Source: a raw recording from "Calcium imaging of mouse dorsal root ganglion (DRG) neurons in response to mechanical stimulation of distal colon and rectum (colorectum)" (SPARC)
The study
Colorectum, spinal nerves and DRGs (T12 to S1) are kept connected ex vivo in 32–34°C Krebs solution. The colorectum is stimulated mechanically (distension, mucosal shear at 20–30 ml/min), then chemically, to characterise the sensitivity of its afferents and locate them among ganglia.

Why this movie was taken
It is one of many routine recordings, not chosen for what it shows. It films an L1 ganglion of a male mouse, 9.4 weeks, saline group; the stimulus, read from the file name, is mucosal shear (fluid flow along the lining). VGLUT2 sensory neurons express GCaMP6f (brighter when calcium rises); only a small share serve the colon. Widefield. Top: fluorescence, reduced in size. Bottom: same field, aligned, each spot's rise over its baseline relative to its surroundings (black none, white 4%), lightly smoothed; field-wide changes are hidden, and movement, focus shifts or debris can light it up. Rings or crescents during shifts are probably dust. 175 frames, 0–34.8 s (about 0.2 s apart), one in 20 kept, so brief events can be missed. Stimulus onset and scale are not recorded.

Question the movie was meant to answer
Do any neurons in this ganglion change calcium during colorectal mucosal shear, and if so which, when and for how long?

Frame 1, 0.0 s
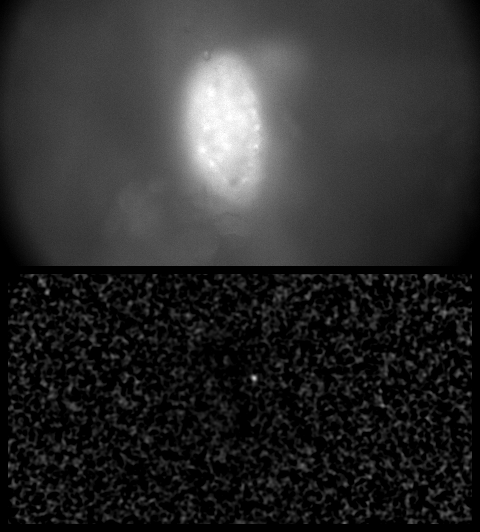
The L1 ganglion is a compact oval packed with the cell bodies of sensory neurons, each sending one axon branch to the periphery and another toward the spinal cord. VGLUT2 neurons here carry GCaMP6f. When a colorectal ending is deformed, mechanically gated channels depolarise it, and spikes travel along the spinal nerve to the ganglion. Spikes that invade the soma open voltage-gated calcium channels, so GCaMP6f reports firing as a brightening that rises fast and decays over hundreds of milliseconds or longer. Mucosal shear should favour endings in or near the lining; most L1 neurons serve skin, muscle or other viscera and should stay silent.

Most of the ganglion is at rest: its glow is resting GCaMP6f fluorescence blurred together from many depths, and the brighter somata within it probably differ in indicator level, depth or resting calcium rather than in firing. One exception is a small, soma-sized spot above its own baseline, which matches a bright cell on the ganglion's flank. That neuron probably already has raised calcium. As shear onset is unknown, this could be an early response, spontaneous firing or a slight local shift; its later time course should help decide. The speckle elsewhere, including outside the ganglion, is noise.

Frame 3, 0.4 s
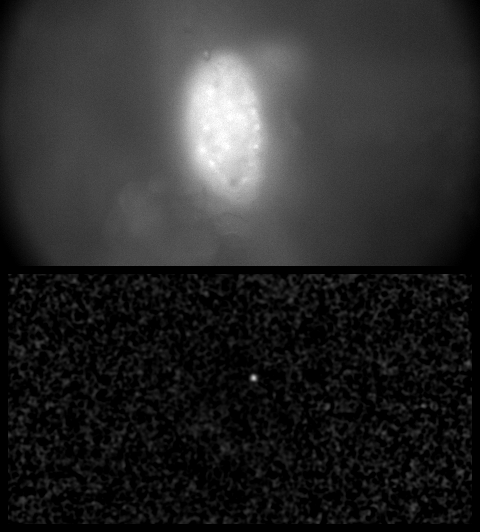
The same flank neuron keeps its calcium raised, and no other soma visibly joins it. Its spot persists in three consecutive samples at the same place, at about the same strength or marginally brighter, so random noise is now an unlikely source. A shift of the ganglion is also less likely, because the neighbouring bright somata along that flank do not light up with it, though a small local movement is still possible.

The hold over 0.4 s does not show that the cell is still firing. In DRG somata, calcium entering with a few spikes is cleared by pumps and mitochondria over hundreds of milliseconds to seconds, so one earlier burst could leave this plateau; continued firing would also sustain it. Without the shear onset, the neuron cannot yet be called a colorectal afferent.

On the opposite, lower flank a very faint patch, several somata wide, is also brightening, by about half a percent since 0.0 s. It has no soma outline, so it could be tissue settling or the blurred light of a deeper active cell. The rest of the ganglion shows no detectable response, as expected if few of its neurons serve the colon or if flow has not yet begun.

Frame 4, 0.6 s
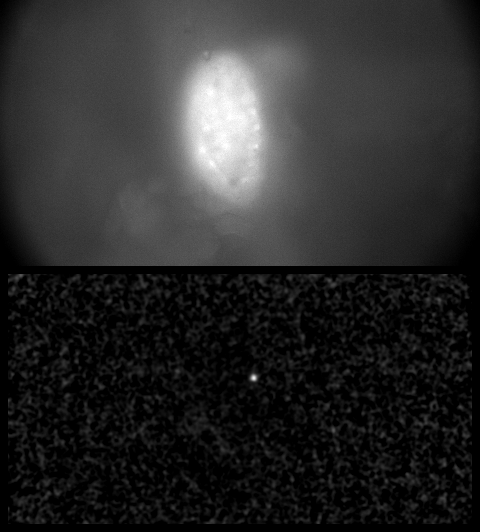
The flank neuron's calcium is still climbing, so it is probably firing now rather than only clearing an earlier burst. Its signal at 0.6 s is about a third stronger than over the first 0.2 s, in the same soma-sized spot. A burst that ended before the recording should only fade, because pumps and mitochondria would be removing calcium with no new entry. In a similar colorectum-to-DRG preparation GCaMP6f resolved single spikes at up to 4 Hz and summed into a raised level above that (PMC6513768), so a climbing, unbroken signal suits several spikes per second. A small local movement could add to the rise, but the neighbouring bright somata do not brighten with it.

The faint patch on the opposite, lower flank persists and is slightly stronger. It lies along the ganglion's margin, blurred over an area much wider than one of the sharp somata, so slight movement there and out-of-focus activity in a deeper cell both remain possible.

No other soma in focus joins in. One clearly active cell among silent neighbours fits either a sparse colorectal input or spontaneous activity, and without a visible onset to compare with the flow, this interval cannot separate them.

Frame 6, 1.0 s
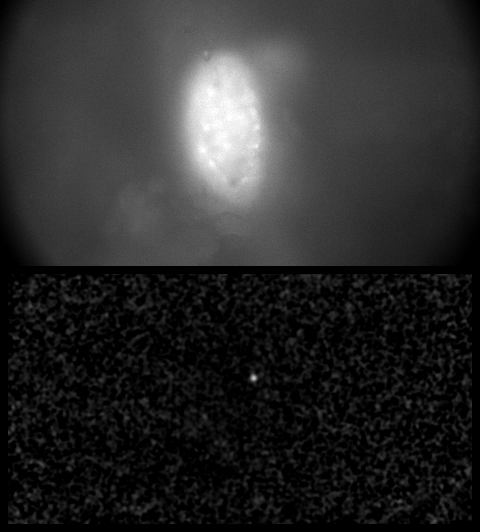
The flank neuron's calcium may be starting to fall. Its signal holds its maximum through 0.8 s and is modestly weaker at 1.0 s, though still far above the surrounding noise. If real, removal by pumps and mitochondria now slightly outpaces entry, as it would when firing slows or stops. One lower sample is not yet a decay, however, and the climb up to 0.6 s still argues that the cell fired during the recording.

The faint patch on the opposite, lower flank is still there at 1.0 s and only slightly weaker. It follows the ganglion's margin rather than outlining somata, so it could reflect slight tissue movement or refocusing. It could also be a deeper neuron whose GCaMP6f light is spread by the tissue above it; its level is too low to choose between these yet.

No other soma shows a convincing calcium rise in focus, so there is still no clear sign of a recruited group of shear-sensitive afferents.

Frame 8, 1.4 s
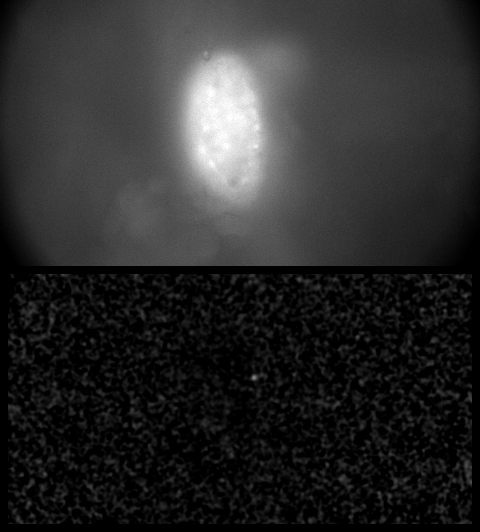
The flank neuron is now clearing its calcium. Its signal falls from 1.0 to 1.2 s and again to 1.4 s, when it is about half its level at 0.8 s and still above the noise. A loss of half in roughly 0.6 s suits pumps and mitochondria removing calcium after firing has slowed or stopped, with GCaMP6f's own unbinding adding some delay. The whole time course is now a transient that was already under way at 0.0 s, grew to a maximum at 0.6 to 0.8 s and is decaying, rather than steady firing.

The neuron's spot shifts marginally at 1.4 s, so a small movement may exaggerate the last step, though it does not readily explain the earlier decline.

The faint patch on the opposite, lower flank fades in parallel over the same samples. Shared timing could mean two cells driven together, one of them deep, but a small movement of the whole ganglion would also change both sides at once.

No other neuron shows a convincing rise. This decay alone cannot link the cell to shear; a second transient timed with other cells would be more informative.

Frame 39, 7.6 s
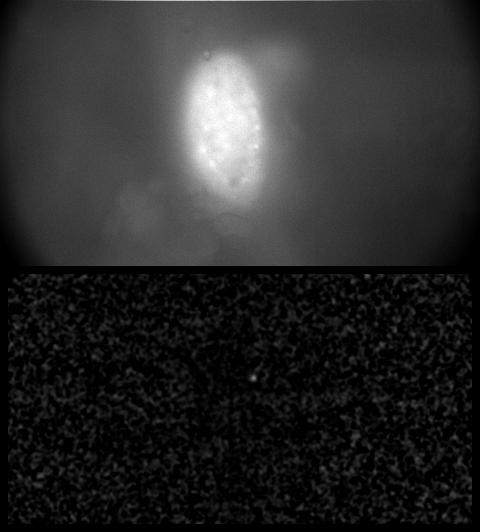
The flank neuron has emptied and then begun to load calcium again. After the first decay it lingers weakly raised, with a small bump near 2.7 s, and reaches its baseline by 4.2 to 4.6 s. From about 4.8 s its calcium rises once more, first over half a second and then more slowly, until at 7.6 s it is back near its 1.4 s level.

The return to baseline separates two episodes, so one early burst with slow clearance cannot explain the signal at 7.6 s. Renewed firing does explain it: calcium entry has again overtaken removal, and the gradual climb suits spikes that become more frequent rather than one sharp burst. The bump near 2.7 s is probably a few extra spikes. A slow shift of this edge-lying cell could produce a similar ramp, but the bright somata farther down the same flank do not climb with it, and the ganglion moves by only a fraction of a soma's width.

The diffuse patch on the opposite flank has gone by about 2 to 3 s and stays absent. No other soma holds a rise. One repeatedly active cell could be firing spontaneously or be driven by flow through the colorectum; the flow's timing is needed to tell.

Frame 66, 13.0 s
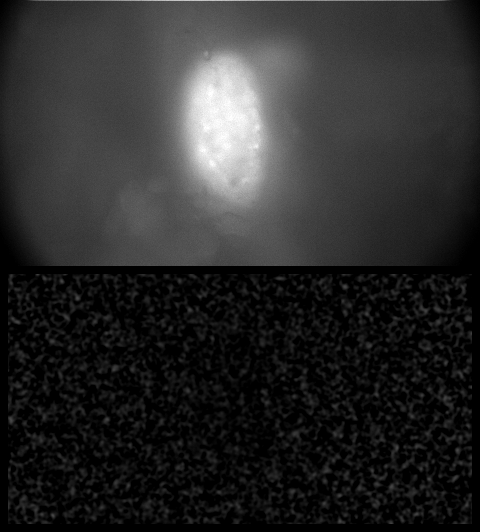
The flank neuron has loaded calcium to a second maximum and then nearly emptied, probably because its firing quickened over several seconds and then stopped. Its signal keeps climbing from 7.6 s, is highest at about 10.2 to 11.4 s, close to its first maximum, then falls step by step and is barely above baseline from 12.6 to 13.0 s. It halves in about 0.6 s, as it did after the first episode. The same pace twice fits one soma's pumps and mitochondria clearing calcium once entry ends, with GCaMP6f unbinding behind it.

A soma that empties this fast must have been supplied with calcium throughout the long climb, so sustained, accelerating firing is the likeliest cause. Focus drift is less likely, since the neighbouring flank somata stay in place and do not dim with it.

No other soma rises as this one falls. In other recordings colorectal mucosal afferents are generally silent at rest and answer light stroking with a brief burst (PMC6288476), which this slow build-up does not closely resemble, although continuous flow is a different stimulus. The silence could mean ended flow, an adapting ending or a pause in spontaneous firing; without stimulus timing, these cannot be separated.

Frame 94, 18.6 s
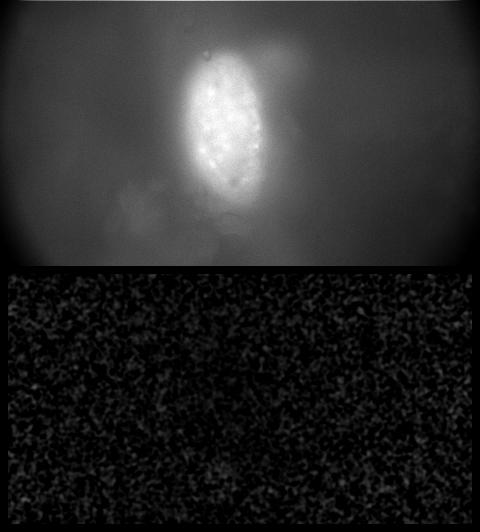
The flank neuron fires once more, weakly, and then falls quiet. Its calcium jumps within about 0.4 s from near baseline at 13.2 s, peaks at 13.8 s at well under half its previous maximum, and decays to near baseline by about 14.8 s. A sharp rise with a decay as fast as before is what a short burst of a few spikes should produce, and slow drift of the ganglion should not. This makes firing the better explanation for the earlier episodes too.

From about 15.5 to 18.6 s the neuron stays at baseline, so it has probably stopped or slowed too far to load the soma with detectable calcium. That would fit an adapting ending, the end of flow or a lapse in spontaneous activity.

No other soma shows a convincing calcium rise. A very faint patch appears from 18.2 to 18.6 s, but it lies at or just beyond the ganglion's lower pole without a soma's outline, beside the soft adjoining tissue, so movement explains it better than firing. There is still no sign of a recruited shear-sensitive group.

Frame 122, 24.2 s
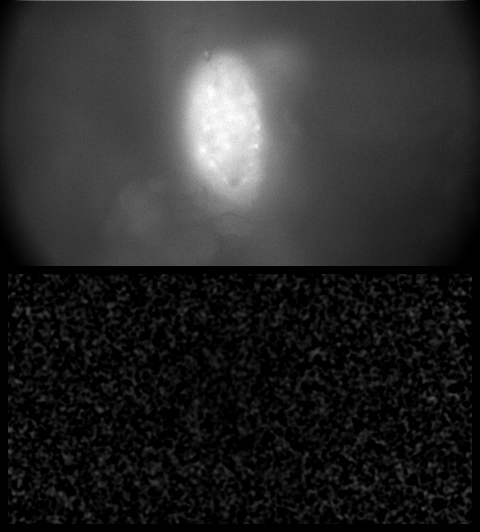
A deeper neuron, or a few close together, may have become active on the ganglion's lower flank, opposite the neuron that fired earlier. A diffuse patch there brightens between 19.4 and 20.2 s, holds a level about 0.6% above its resting fluorescence for some four seconds, and is still raised, though weaker, at 24.2 s. It lies in the same place as the faint patch of the first 1.5 s.

The patch is two to three times as wide as a sharply focused soma, as expected when tissue above a deep cell scatters its GCaMP6f light. The rise within a second and the plateau suit a few seconds of repeated spiking. Movement explains it less well: the ganglion shows no matching step in position, the bright somata bordering the patch do not brighten with it, and no darkening appears beside it in the fluorescence itself. Still, it lies on the ganglion's steep edge, where a very small local change in focus could mimic a weak response, and it outlines no single cell.

The first neuron stays at baseline, so firing at its earlier level has not resumed. If the patch is neuronal, activity has passed to a different cell rather than recruiting a group; whether flow began near 19.6 s is not recorded.

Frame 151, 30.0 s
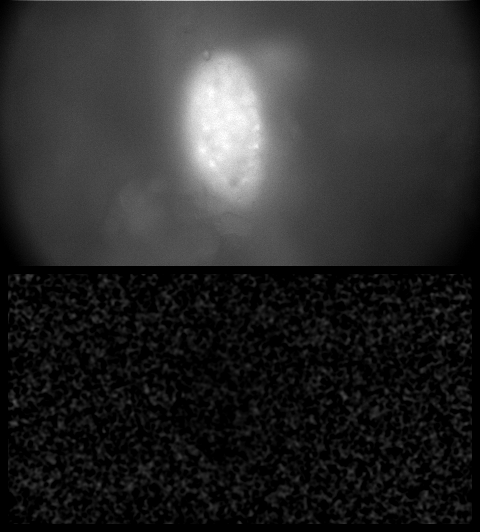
The ganglion becomes quiet again. The diffuse patch on the lower flank, which dipped at 24.2 s, recovers to its full level at 24.4 to 24.6 s and then fades over about a second, nearly gone by 25.6 s. It therefore stood for roughly five seconds in all. The fall is about as fast as the first neuron's clearance, which fits firing that stopped in a deep or out-of-focus cell, though a local focus change that relaxed is not excluded.

The first neuron shows no return in any sample of this interval, which suggests a lasting stop or slowing rather than a short pause between bursts.

A bright soma farther down the same flank as that neuron stands very slightly above the local noise, and a softer spot below it does the same. Neither has an onset: the soma's contrast with its surroundings has crept up steadily since the recording began. A creep shared by neighbours and spread over tens of seconds fits slow focus change or uneven bleaching better than spikes.

If flow is running now, it is not driving a clear new calcium rise in these L1 somata. A few spikes in a deep cell could still be lost, because out-of-focus glow dilutes a small GCaMP6f rise.

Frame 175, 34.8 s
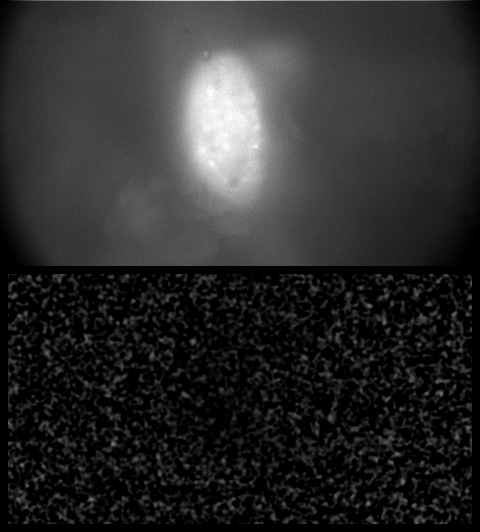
The ganglion ends the recording without a convincing new calcium response. The stronger speckle at 34.8 s extends well outside the ganglion, so it is not firing. The bright soma on the first neuron's flank still stands slightly above the local noise to the end, continuing a slow, even creep with no onset, and a softer spot just below it shares the rise until about 33 s and then fades. Gradual focus change or uneven bleaching explains them better than spikes, though very slow low-rate firing cannot be excluded.

One flank neuron is therefore the only strong candidate: calcium raised from 0.0 to about 4 s and again from about 5 to 12.5 s, then a short burst from about 13.4 to 14.4 s and no return. Its fast falls and its sharp last rise make firing the best explanation. The diffuse patch on the opposite lower flank, raised from about 19.6 to 25 s and weakly in the first 1.5 s, is a second, less certain candidate. Without the flow's timing, neither can be called a shear response. Nor does the silence elsewhere show that L1 lacks shear-sensitive afferents: weak, deep or brief responses could be missed.

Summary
The L1 ganglion houses sensory neurons whose endings turn deformation into spikes. Spikes that invade the soma let calcium in, and GCaMP6f brightens. Most somata here showed no detectable change.

One flank neuron was active repeatedly. Its calcium, already raised at 0.0 s, climbed by about a third to a maximum at 0.6–0.8 s, halved by 1.4 s, lingered weakly until about 4 s and reached baseline at 4.2–4.6 s. It then climbed gradually from about 4.8 s to a second maximum near 10.2–11.4 s and fell within about a second. A short burst followed, rising at about 13.4 s and decaying by about 14.8 s, and the cell then stayed quiet. The two large falls each halved the signal in about 0.6 s, as expected of one soma clearing calcium once entry ends.

On the opposite, lower flank a diffuse patch much wider than a sharp soma brightened weakly in the first 1.5 s and again from about 19.6 to 25 s, holding a steady level for most of those five seconds. It may be the scattered light of a deep neuron or a few neighbours.

A second bright soma, farther down the first neuron's flank, crept upward through the whole recording without an onset, probably by slow focus change or uneven bleaching.

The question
The movie answers partly. One neuron very probably changed its calcium, in three episodes: 0–4 s (already begun at 0.0 s), about 5–12.5 s and 13.4–14.4 s. Movement explains this poorly, because its neighbours do not change with it and the last rise takes under half a second. The lower-flank patch, at about 0.2–1.5 s and 19.6–25 s, is a possible second response of low to moderate confidence; it reaches only about 0.6% and outlines no cell. The creeping soma is not a good candidate. Neither response can be tied to shear without its onset. Spontaneous firing is a real alternative: in another study about 10% of lumbar DRG neurons in control mice were judged spontaneously active (PMC11017743). Silence elsewhere does not exclude shear-sensitive afferents in L1.

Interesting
1. The flank neuron's calcium climbs over several seconds, then falls in about one. This probably means firing that gradually speeds up and stops abruptly. Colorectal mucosal afferents are described as silent at rest and bursting briefly when stroked (PMC6288476), so a slow build-up would be unusual for one, unless steady flow drives it differently. Confidence in firing is fairly high, in its cause low. Recording its spikes during timed flow would settle both.

2. The diffuse patch lights up twice in one place, first together with the flank neuron and later without it. It could be a deep afferent with its own stimulus history, or a small focus change at the ganglion's steep edge. The step-like start, the plateau and the unchanged bordering somata favour a cell; confidence is low to moderate. Imaging the same ganglion at several depths during repeated flow would test it.

3. The first neuron's nearest bright neighbours show no clear shared rise during its episodes. In mice with colitis, coupling between DRG neurons was found in about 12% of neurons, against under 1% in controls (PMC4602093), so its absence would fit a saline-group animal. Confidence is low with one clearly active cell. Stimulating single somata with and without a gap-junction blocker, in saline and inflamed mice, would test it.

